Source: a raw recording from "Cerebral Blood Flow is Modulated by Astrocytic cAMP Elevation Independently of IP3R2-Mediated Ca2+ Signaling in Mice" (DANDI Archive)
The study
The authors ask whether raising cAMP in mouse cortical astrocytes changes vessel diameter, and whether this needs calcium release through IP3R2. In test mice, astrocytes express bPAC, an enzyme that makes cAMP under blue light.

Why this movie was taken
It is one of many recordings, from the control group for the bPAC mice; it was not chosen for what it shows. Male, 12 weeks, ketamine-xylazine anaesthesia. The metadata list an Itpr2 (IP3R2 gene) strain; whether this animal is a knockout, and what virus it received, if any, is unclear. Somatosensory cortex is seen from above with a one-photon macroscope. Albumin-mScarlet labels plasma, so vessels are bright. Left: fluorescence. Right: smoothed change from the first 18 s, -5% (black) to +5% (white); bright lines on both walls mean widening, dark lines narrowing, one of each movement. Blue light: 18.9 to 19.9 s; its leak can dim all vessels. The clip is an excerpt, 0 to 119.2 s, 150 frames about 0.8 s apart, each averaging 4 raw frames. Sideways shifts were corrected and broad brightness changes divided out. Bleaching background can slowly brighten vessels. Scale unknown; the picture may be rotated or mirrored.

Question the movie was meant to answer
In a control mouse, does the width of surface vessels change around a blue-light pulse, and if so, when and where?

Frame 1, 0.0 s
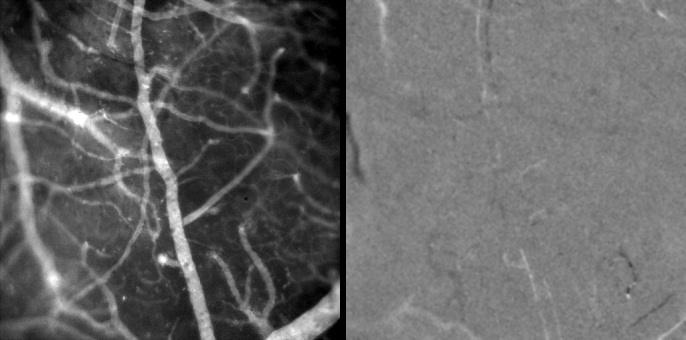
Pial arteries and veins spread over the somatosensory cortex, with their lumens filled by albumin-mScarlet plasma. Arteries deliver blood to penetrating arterioles and veins collect it. Contractile smooth muscle in the arterial wall sets diameter and hence flow, while veins change calibre less and more passively. Astrocytes, unlabelled here, contact vessels through their endfeet and the glia limitans. In bPAC mice the blue pulse would raise astrocytic cAMP, and IP3R2, their main ER calcium-release channel, may or may not be needed for any vessel response. This control asks what the vessels do with the light, probably without bPAC; whether IP3R2 is present is unclear.

Before the light, the network is perfused and close to its resting calibre, since most vessels barely stand out in the change map. The lower central trunk has faint bright lines on both walls, so it is probably slightly wider than its own 18 s average, consistent with spontaneous vasomotion. Its upper part, with one bright and one dark wall, has shifted rather than changed width, as has the large vessel in the lower corner. A beaded dark line along a fine vessel suggests a momentary gap in plasma, perhaps from passing red cells. Branching alone does not settle which trunks are arteries.

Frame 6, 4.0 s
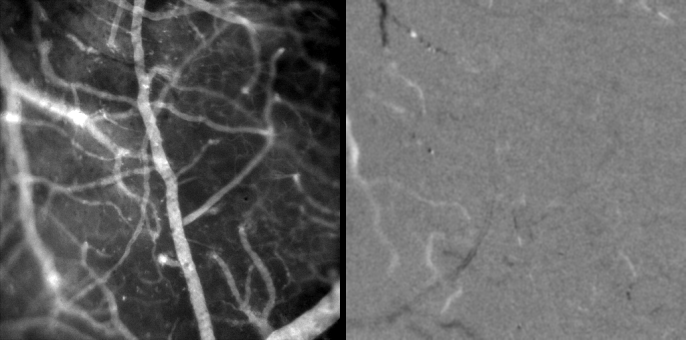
The blood within several vessels on one side of the field is changing its plasma content from second to second, all well before the light. The large side vessel goes from below to above its average, and connected branches near it are brighter by 4.0 s, after some lower ones had dimmed at 1.6 s. A neighbouring oblique vessel meanwhile darkens progressively from 2.4 s over a lengthening stretch.

Each signal is mostly one band along the lumen rather than a line on each wall. Neighbouring branches also differ in sign, which argues against a global brightness change. Streams richer or poorer in red cells, which exclude labelled plasma and absorb light, probably pass through and mix; small calibre changes in thin vessels or slight focus shifts remain possible. The fine vessel near the corner, whose beaded gap was visible at first, refills with plasma by 4.0 s, so that gap lasted about 3 s.

The central trunk returns from roughly 0.6 to 0.9% above its average width at 0 to 1.6 s to its average by 2.4 s. A small relaxation and return fits spontaneous vasomotion, and sets the variability any light response must exceed.

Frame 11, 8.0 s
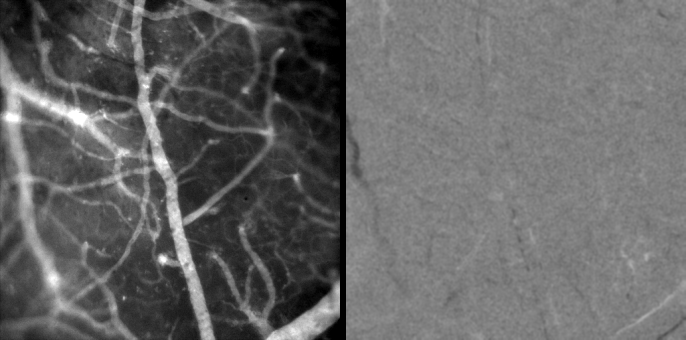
Plasma content keeps fluctuating in the side vessel and its branches while resting calibre holds, still before the light. The brightening in the upper side vessel at 4.0 s fades as lower connected branches brighten at 4.8 s. A weaker version appears above at 6.4 s and lower down at 7.2 s, then the upper stretch is dark at 8.0 s. This order fits plasma-rich and cell-rich streams moving down the trunk and dividing among its branches. That would suggest an artery, but with 0.8 s between frames neither flow direction nor rhythm is secure.

The oblique vessel's darkening has largely cleared by 5.6 s, supporting a passing stream over constriction. Two vessels meeting farther up brighten together at 4.8 s, then fade within a frame, too briefly for a sustained smooth-muscle response.

The large corner vessel's opposite-signed walls swap between frames, so it is shifting back and forth, probably with breathing or pulsation, without clear widening.

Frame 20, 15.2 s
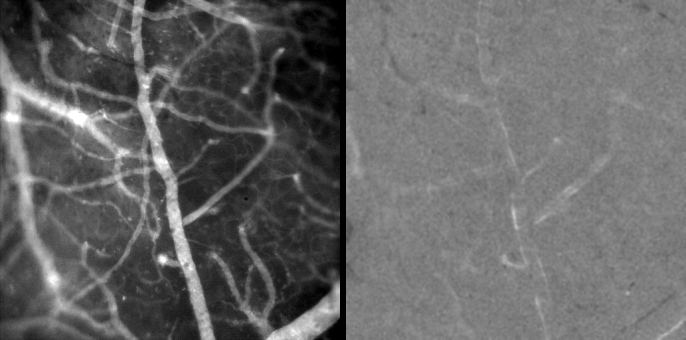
The central trunk narrows slightly and then widens before the light, so its wall is active on its own. Both its walls carry dark lines around 9.6 s, when it is about 0.7% below its average width, and by 15.2 s it is about 0.8% above. Its oblique side branch goes the same way, from about 1% narrower to 1.6% wider, and brightens across its lumen as a fuller vessel would. One motion would hardly narrow and widen two differently oriented vessels together, so this is probably spontaneous arterial vasomotion, with passive stretch by blood pressure as an alternative. Light cannot be the cause.

Plasma and red-cell streams still pass through the rest of the network. The side vessel's upper stretch is bright at 9.6 s, and lower connected branches brighten at 10.4 and 11.2 s. The upper stretch is dark again at 11.2 s, and lower branches darken by 12.8 s. Bright then dark phases in the same order strengthen the case for downstream passage, although aliasing still leaves direction uncertain. The large oblique vessel and its thin offshoot are bright together at 9.6 s and dark at 14.4 s, as a shared stream would be.

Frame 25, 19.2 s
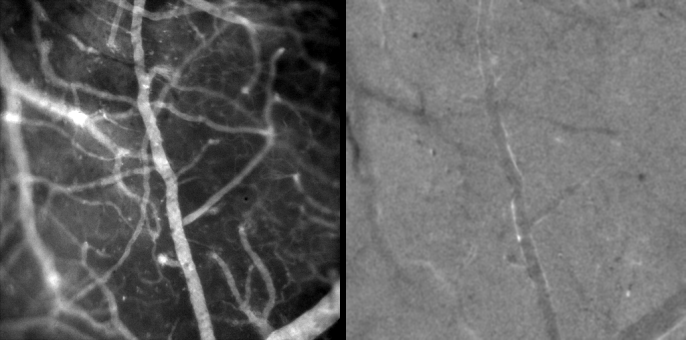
The blue pulse has begun, but the vessels' abrupt shared dimming is not evidence of constriction. The central trunk, the large oblique and corner vessels and several branches darken across their lumens at 19.2 s, most strongly in the brighter vessels. They do so together within one frame, unlike the earlier passing streams, which fits blue-light leak. Smooth muscle would be unlikely to narrow so many vessels this synchronously.

Under this dimming the central trunk is actually widening. The widening of 15.2 s had gone by 16.8 s, and at 17.6 s both walls were partly dark, with the trunk about 0.8% narrower than its average. It is back at average by 18.4 s, before the light, and about 1.1% wider at 19.2 s. Its oblique side branch follows the same course, from 1% narrower to 1.3% wider. The bright wall stretches are uneven, paired near the upper end but mostly on one side elsewhere, so some displacement is mixed in. Because the swing started before the pulse and resembles the one at 15.2 s, spontaneous vasomotion is the likelier cause. A light response would have to exceed such swings.

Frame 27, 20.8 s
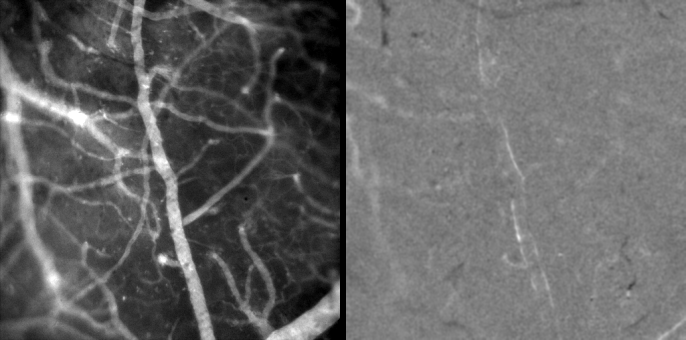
The shared dimming ends with the blue pulse, so it was light leak and not constriction. By 20.0 s most vessels are back near their averages, faster than contracted smooth muscle would be expected to relax, and at 20.8 s the side and large oblique vessels are slightly brighter as bands, as when plasma-rich streams passed before.

The central trunk differs. Its wall lines remain in the same stretches at 19.2, 20.0 and 20.8 s: one wall along the middle, the opposite wall just below, and parts of both walls farther down. The facing walls show no clear dark lines, so slight, uneven widening is now more plausible than displacement alone. It was already present about 0.3 s after light onset, probably too early for light-driven relaxation of smooth muscle, so spontaneous vasomotion is a better guess. Three frames are still too few to call it sustained. The corner vessel brightens along only one wall and then fades, so it probably just moved.

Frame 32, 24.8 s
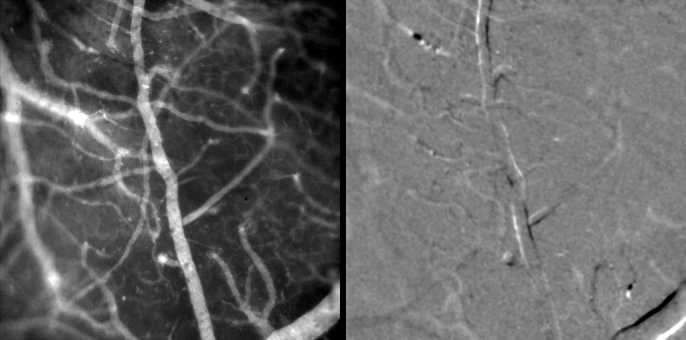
The cortical surface and its vessels begin to deform about 3 to 4 s after the pulse, while the central trunk's small widening has already ended. The trunk is within 0.2% of its average width at 21.6 s, and its oblique side branch is back as well, so that widening lasted only about 2 s. From 23.2 to 24.8 s the trunk's upper and lower stretches each brighten on one wall and darken on the other, while the middle brightens on the opposite wall, so it is bending alternately to either side. Its oblique side branch shifts toward the upper trunk, and the corner vessel, after its walls swap sign, moves the other way and blurs. The trunk measures up to 1% wider during this, but the side branch does not, so bending or focus may account for it. Uneven tissue motion, from breathing, pulsation or a body movement, is likely; the timing alone does not implicate light.

A short link between two converging fine vessels near the corner loses about a quarter of its plasma contrast from 21.6 to 24.0 s. It starts before the deformation peaks, so packed or slowed red cells are a likely cause, though narrowing is possible. Band-like brightening of side branches at 21.6 and 23.2 s fits continuing plasma streams.

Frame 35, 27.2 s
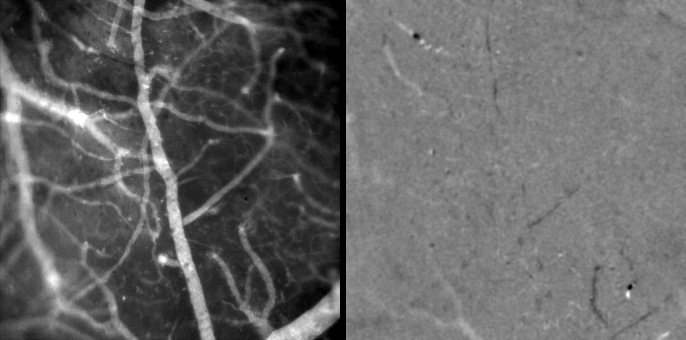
The cortical surface settles back and the vessels return to nearly their pre-light positions, about 7 s after the pulse ended. The central trunk's opposite-signed walls and the large corner vessel's shift persist at 25.6 s, weaken by 26.4 s and have almost gone by 27.2 s, as in passive tissue motion.

The trunk and its oblique side branch now narrow together. At 26.4 s the trunk is about 0.6% and the branch about 1.8% below the pre-light width, and both remain slightly narrow at 27.2 s, when the branch is darker across its lumen. The dark lines left on the upper trunk and the branch therefore probably include real narrowing, comparable to the dips before the light. Residual motion still adds uncertainty. A return swing of vasomotion fits better than a light response.

Plasma streams continue as before. The side vessel's upper stretch and a connected branch brighten at 25.6 s, lower branches at 26.4 s, and only the lowest stretch stays clearly bright at 27.2 s, an order that again suggests downstream passage. A thin vessel near the upper side turns from dark to bright over the same frames.

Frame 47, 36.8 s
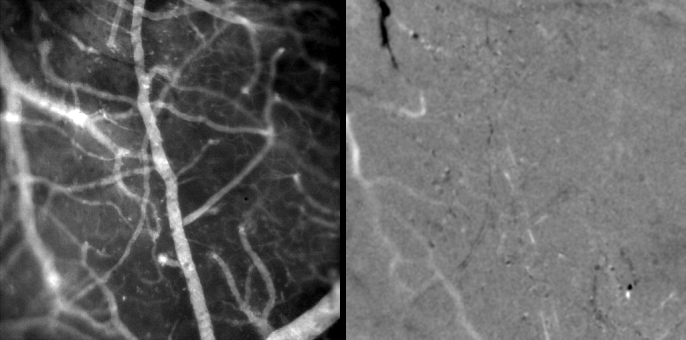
The central trunk and its oblique side branch widen together from 29.6 to 35.2 s, roughly 10 to 15 s after the pulse, then return by 36.8 s. The trunk is about 0.6 to 1.1% wider than before the light and the branch about 0.4 to 1.4%. The bright wall line changes side along the trunk, and the upper stretch has a dark facing wall, so slight bending is superimposed. The corner vessel shifts at 32.0 and 33.6 s without the same width change. A shared rise in two connected vessels, but not in the corner vessel, fits an arterial tree in vasomotion. The swing is hardly larger than those before the light, so it is not good evidence for a light effect.

A thin vessel near the upper side shows strong swings in plasma content. It empties at a bend into the large oblique vessel, where its stream keeps to one lane, so the two together look like a loop. Thin vessel and lane are bright at 32.0 s, the upper stretch is partly dark at 33.6 s, faintly bright at 35.2 s, then very dark at 36.8 s while the bend stays bright. Such rapid reversals fit alternating plasma and packed red cells better than constriction. The side vessel's streams continue too.

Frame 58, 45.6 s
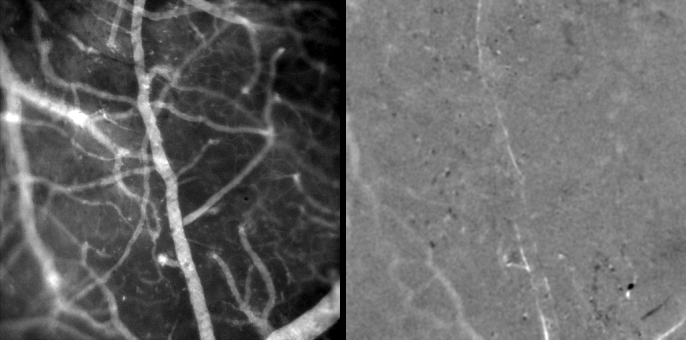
The central trunk narrows back to its pre-light width and then widens again, 17 to 26 s after the pulse. It is slightly wide at 40.0 s, at its average from 40.8 to 42.4 s, and about 1.4% wide at 44.8 and 45.6 s. Its oblique side branch falls to about 1.5% below its own average near 42 s and recovers to it by 44.8 s, so the two move together although their levels differ. The corner vessel shifts mainly at 40.0 and 41.6 s and cannot explain this. Slow, irregular vasomotion is the best reading; alternating wall lines show that some bending remains.

At 38.4 s a fine side branch brightens where it meets or crosses the trunk. This alone cannot show that it drains into the trunk, and the trunk's changing calibre makes an artery more likely than a vein.

The thin vessel near the upper side turns dark down to its bend by 41.6 s, then partly bright, consistent with red-cell packets passing. The side vessel's upper stretch fluctuates but stays above average, from plasma enrichment or slow bleaching drift rather than demonstrated widening.

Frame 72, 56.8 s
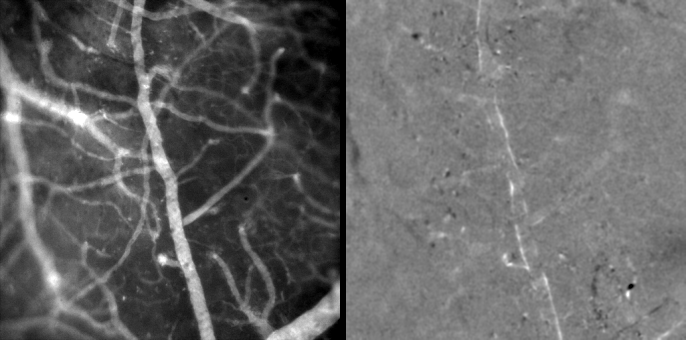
The central trunk dilates abruptly at 55.2 s, about 35 s after the pulse, after staying near its average width since 47.2 s. It goes from 0.2% below to 1.4% above within one frame and reaches 1.8% by 56.8 s, its largest width so far. The oblique side branch, narrow and dark at 54.4 s, turns 1.4% wide and bright at the same moment. In the trunk's middle and lower stretches both walls move outward, although unequally, so widening explains the bright lines better than displacement alone. The corner vessel moves mainly from 47.2 to 51.2 s, when the trunk is quiet. The shared step fits vasomotion in an arterial tree; so fast a rise could also include passive stretch from a pressure change. It comes too late, after too many other swings, to assign to the light.

The side vessel's plasma-rich phase includes a lower branch at 47.2 s, but its upper stretch is below average by 56.8 s, arguing against bleaching drift. The thin vessel near the upper side swings between dark and bright, consistent with red-cell packets.

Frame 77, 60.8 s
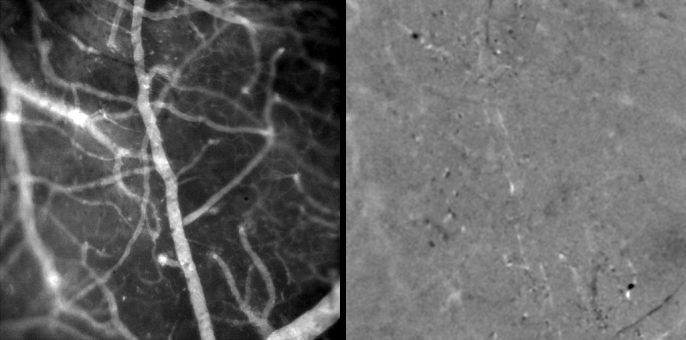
The central trunk is settling back toward its pre-light calibre, about 37 to 41 s after the pulse. Still nearly 1% wide at 57.6 s and again at 60.0 s, it is within about 0.25% of its average by 60.8 s, and its oblique side branch has become slightly narrow. Its long wall lines fade by 58.4 s, partly return at 59.2 s and are weak by 60.8 s, which follows this partial rebound. At 59.2 s the upper stretch has one bright and one dark wall while the corner vessel's walls also take opposite signs, so tissue motion contributes there.

A small patch on one wall farther down stays bright throughout; a local bulge of the wall, a steady plasma lane near the joining branches or residual displacement could explain it.

Plasma streams continue: the side vessel's upper stretch turns from dark to bright by 57.6 s and fades by 60.8 s, while the large oblique vessel and its offshoot brighten together at 58.4 s only.

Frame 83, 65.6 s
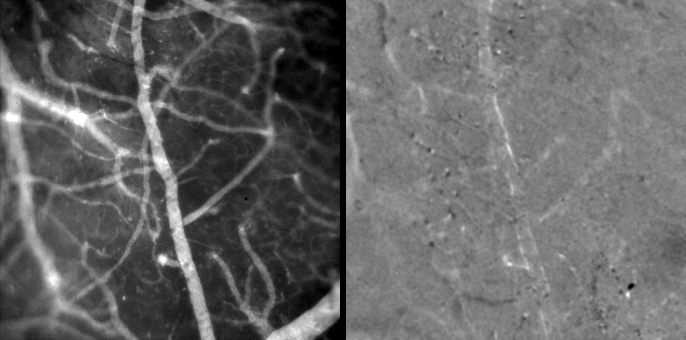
The central trunk dilates again over about 4 s, roughly 42 to 46 s after the pulse. It goes from 0.4% below its average width at 61.6 s to 1.2% above at 65.6 s, and its oblique side branch from about 1.2% narrow to 1% wide, also brightening along with the vessel at its far end. The trunk's bright line lies on one wall below the upper junctions and on the opposite wall farther down, with a fainter facing line in the lower stretch, so the widening is uneven or mixed with bending. The corner vessel swings from frame to frame instead. Repeated, shared swings of this kind fit vasomotion and make light an unlikely cause.

The side vessel brightens at 63.2 s and its lower branches at 64.0 s, repeating the probable downstream order. Near the upper side, the thin vessel and the lane it feeds in the large oblique vessel alternate rapidly.

A fine curved vessel low in the field loses about a third of its plasma contrast between 60.0 and 62.4 s and stays dark, unlike the passing streams. A stall with packed red cells is probable; narrowing is possible.

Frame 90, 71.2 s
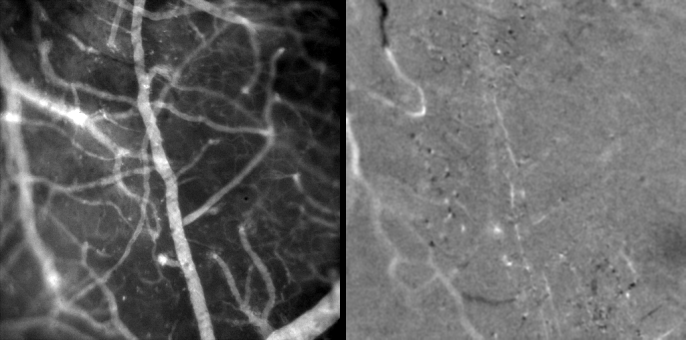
Labelled plasma appears at a new point between the fine vessels beside the central trunk, and may be leaking from one of them. A spot stands out at 68.8 s where fine vessels converge, about 49 s after the pulse; it brightens steadily and has a soft halo by 71.2 s. Unlike the streams, it stays in place and spreads outward instead of running along a lumen. A focal escape of albumin is plausible, but plasma filling a deeper, blurred vessel could look similar.

The central trunk reaches its widest again, about 1.8% above average at 67.2 s, and has subsided to about 0.8% by 71.2 s. The oblique side branch peaks and falls with it, so this is another vasomotion swing rather than bending alone.

The thin vessel near the upper side carries sharply separated blood: at 71.2 s its upper stretch is dark while the stretch below is bright around the bend and into a lane of the large oblique vessel. Alternating red-cell-rich and plasma-rich packets fit better than local narrowing. The side vessel and lower branches are bright together at 71.2 s, so their flow direction stays uncertain. The fine curved vessel remains dark, supporting a stall.

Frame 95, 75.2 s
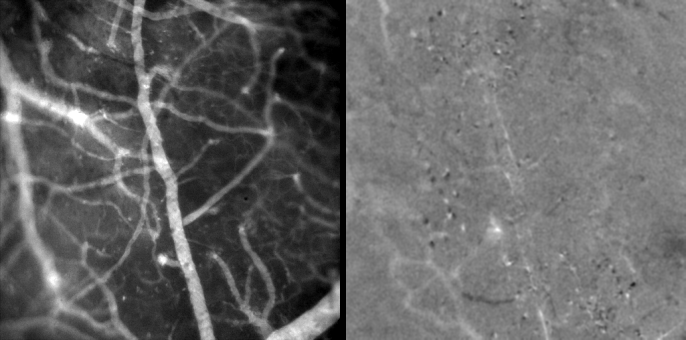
The possible plasma leak beside the central trunk keeps growing, about 52 to 55 s after the pulse. From 72.0 to 75.2 s its centre brightens and its halo broadens until it reaches about one trunk width in every direction. Such spread from a fixed source fits albumin escaping into tissue or a perivascular space, though a deeper vessel out of focus is not excluded.

The short link between two fine vessels near the corner, short of plasma since the first seconds after the pulse, regains its earlier contrast between 72.0 and 74.4 s. Complete recovery of this kind fits red cells clearing from it.

The thin vessel near the upper side clears its packed red cells within one frame: its upper stretch turns from dark at 71.2 s to bright at 72.0 s, is near average at 72.8 s, and brightens again into the large oblique vessel at 74.4 s. Constriction is unlikely to reverse so fast.

The central trunk has narrowed back to its average by 75.2 s, with its side branch, ending the last dilation. The side vessel fades while lower branches stay faintly bright, as after a plasma-rich stream. The fine curved vessel remains dark.

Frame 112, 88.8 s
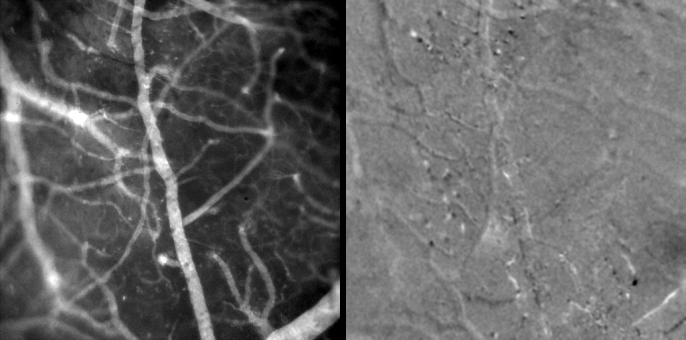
The presumed plasma leak beside the central trunk stops growing and evens out, about 56 to 69 s after the pulse. Its centre fades by roughly half from 79.2 to 87.2 s while the halo around it holds, as when a short release ends and the albumin disperses.

Plasma is also being redistributed among fine vessels. A thin vessel that meets the end of the dark curved one gains plasma between about 77 and 83 s and keeps it, so flow or red cells may have shifted between neighbouring paths.

A slender vessel alongside the trunk shows a dark line, faint at 80.0 s and stronger by 84.0 to 86.4 s. It does not follow the trunk's width, and a bright line beside its upper part points to displacement; the brighter leak next to it may also exaggerate the contrast. Narrowing is not established, nor is its identity as an artery.

The trunk stays within about 0.8% of its average, a quiet spell of the vasomotion. The side vessel's lower branches lose most of their plasma-rich signal after 80.0 s, and the corner vessel keeps shifting.

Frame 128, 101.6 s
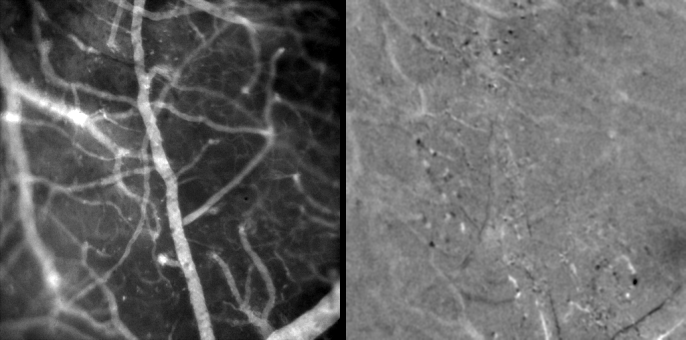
Red-cell-rich and plasma-rich blood keeps alternating through the thin vessels, about 69 to 82 s after the pulse. The thin vessel near the upper side is dark at 88.8 s, bright in its upper stretch at 91.2 s and down to its junction near the large oblique vessel by 92.8 s. It then darkens from the top at 95.2 s, along its length by 97.6 s, and is bright again from 99.2 s. This order suggests flow toward the junction, though aliasing is possible. The side vessel and its lower branches brighten most at 95.2 s, then fade. The short link near the corner vessel loses plasma again around 97 s.

The central trunk constricts slightly: after a brief widening of about 0.8% at 91.2 s it falls to 1% below average at 100.0 and 100.8 s, its narrowest yet, and its oblique side branch to about 1.6% below, before both recover at 101.6 s. The trunk's lowest stretch has one bright and one dark wall by 99.2 s, so that part is also displaced. The slender vessel's dark line nearly vanishes at 91.2 and 95.2 s, strengthens at 97.6 and 99.2 s, then weakens, which fits displacement or passing red cells. The plasma patch fades little, and the fine curved vessel remains dark.

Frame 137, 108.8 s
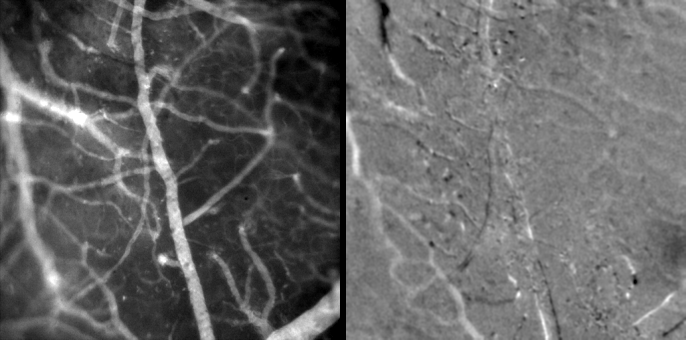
Blood in the thin vessel near the upper side keeps flowing toward its junction, and the streams now appear to pass into the large oblique vessel, about 82 to 89 s after the pulse. The thin vessel's upper stretch is bright at 102.4 s and its whole length by 104.0 s. At 105.6 s its top is dark while brightness rounds the bend, and a patch appears along one side of the oblique vessel. At 108.8 s its dark top again lies behind a bright stretch, with a brighter lane in the oblique vessel. Plasma and red-cell packets joining a larger vessel and staying in a lane make that vessel probably a vein, though aliasing could disguise direction.

The side vessel and its lower branches brighten together at 105.6 s; the branches stay brighter at 106.4 s as the upper stretch fades, again suggesting downstream passage.

The slender vessel's dark line comes and goes, and the central trunk and corner vessel keep shifting, so no sustained calibre response is visible. The fine curved vessel stays dark.

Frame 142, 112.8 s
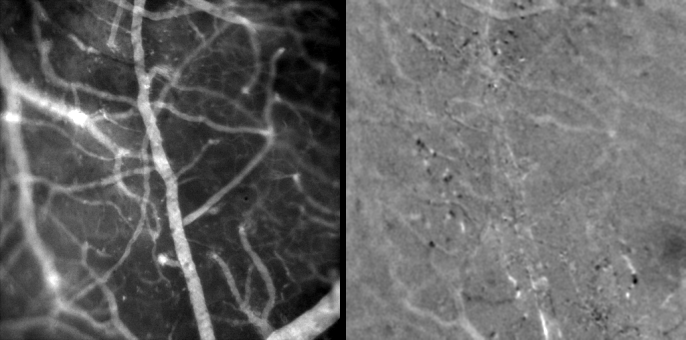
Plasma-rich blood clears down the side vessel into its branches, about 89 to 93 s after the pulse. The upper stretch is brightest at 111.2 s, the lower connected branches stand out most at 112.0 s, and by 112.8 s only the lowest branches remain clearly bright. This is one of the cleaner examples of the probable downstream order.

The thin vessel near the upper side brightens right down to its junction at 109.6 s, then has a dark top again at 111.2 s, when a faint dark streak lies along the large oblique vessel. Red-cell-rich blood may be joining that vessel as plasma-rich blood did, weakly supporting a vein.

The central trunk widens by about 0.8% at 111.2 s, when its middle wall line peaks, and its oblique side branch widens with it; the trunk is still about 0.5% wide at 112.8 s. The corner vessel swings frame to frame instead, so motion does not explain the shared change, which is as small as the vasomotion before the light. The slender vessel's dark line almost disappears by 112.8 s, so it was not a lasting contraction.

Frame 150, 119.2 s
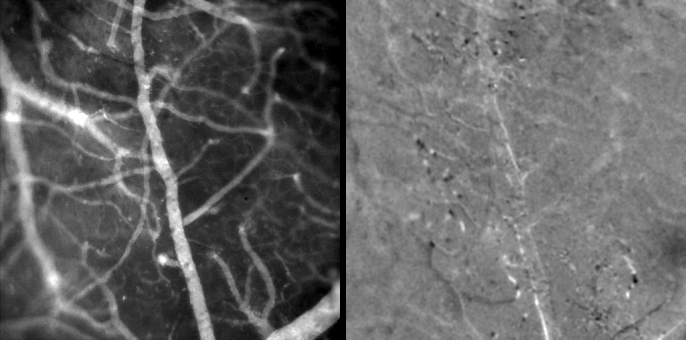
The central trunk and its oblique side branch dilate together once more, about 94 to 99 s after the pulse. The trunk is 1.4% wide at 113.6 s, falls to about 0.6% at 116.0 s as its wall lines fade, and returns to 1.5% at 117.6 and 118.4 s; the branch dips and recovers with it, reaching 1.7% and brightening across its lumen. The bright line still alternates between the trunk's walls, so slight bending is superimposed, while the corner vessel's wall signal reverses independently.

Packed red cells probably enter the slender vessel beside the trunk. A dark band appears along it at 116.0 s, is strongest at 116.8 s, and has nearly cleared by 119.2 s. One band along the lumen that reverses within seconds fits a cell-rich stream better than smooth-muscle contraction. A lower branch of the side vessel alternates too, bright at 115.2 s and dark at 116.0 and 119.2 s.

To the end, this control shows repeated arterial widening and narrowing of 1 to 2%, but no sustained calibre change attributable to light. The fine curved vessel is still dark and the plasma patch has not cleared.

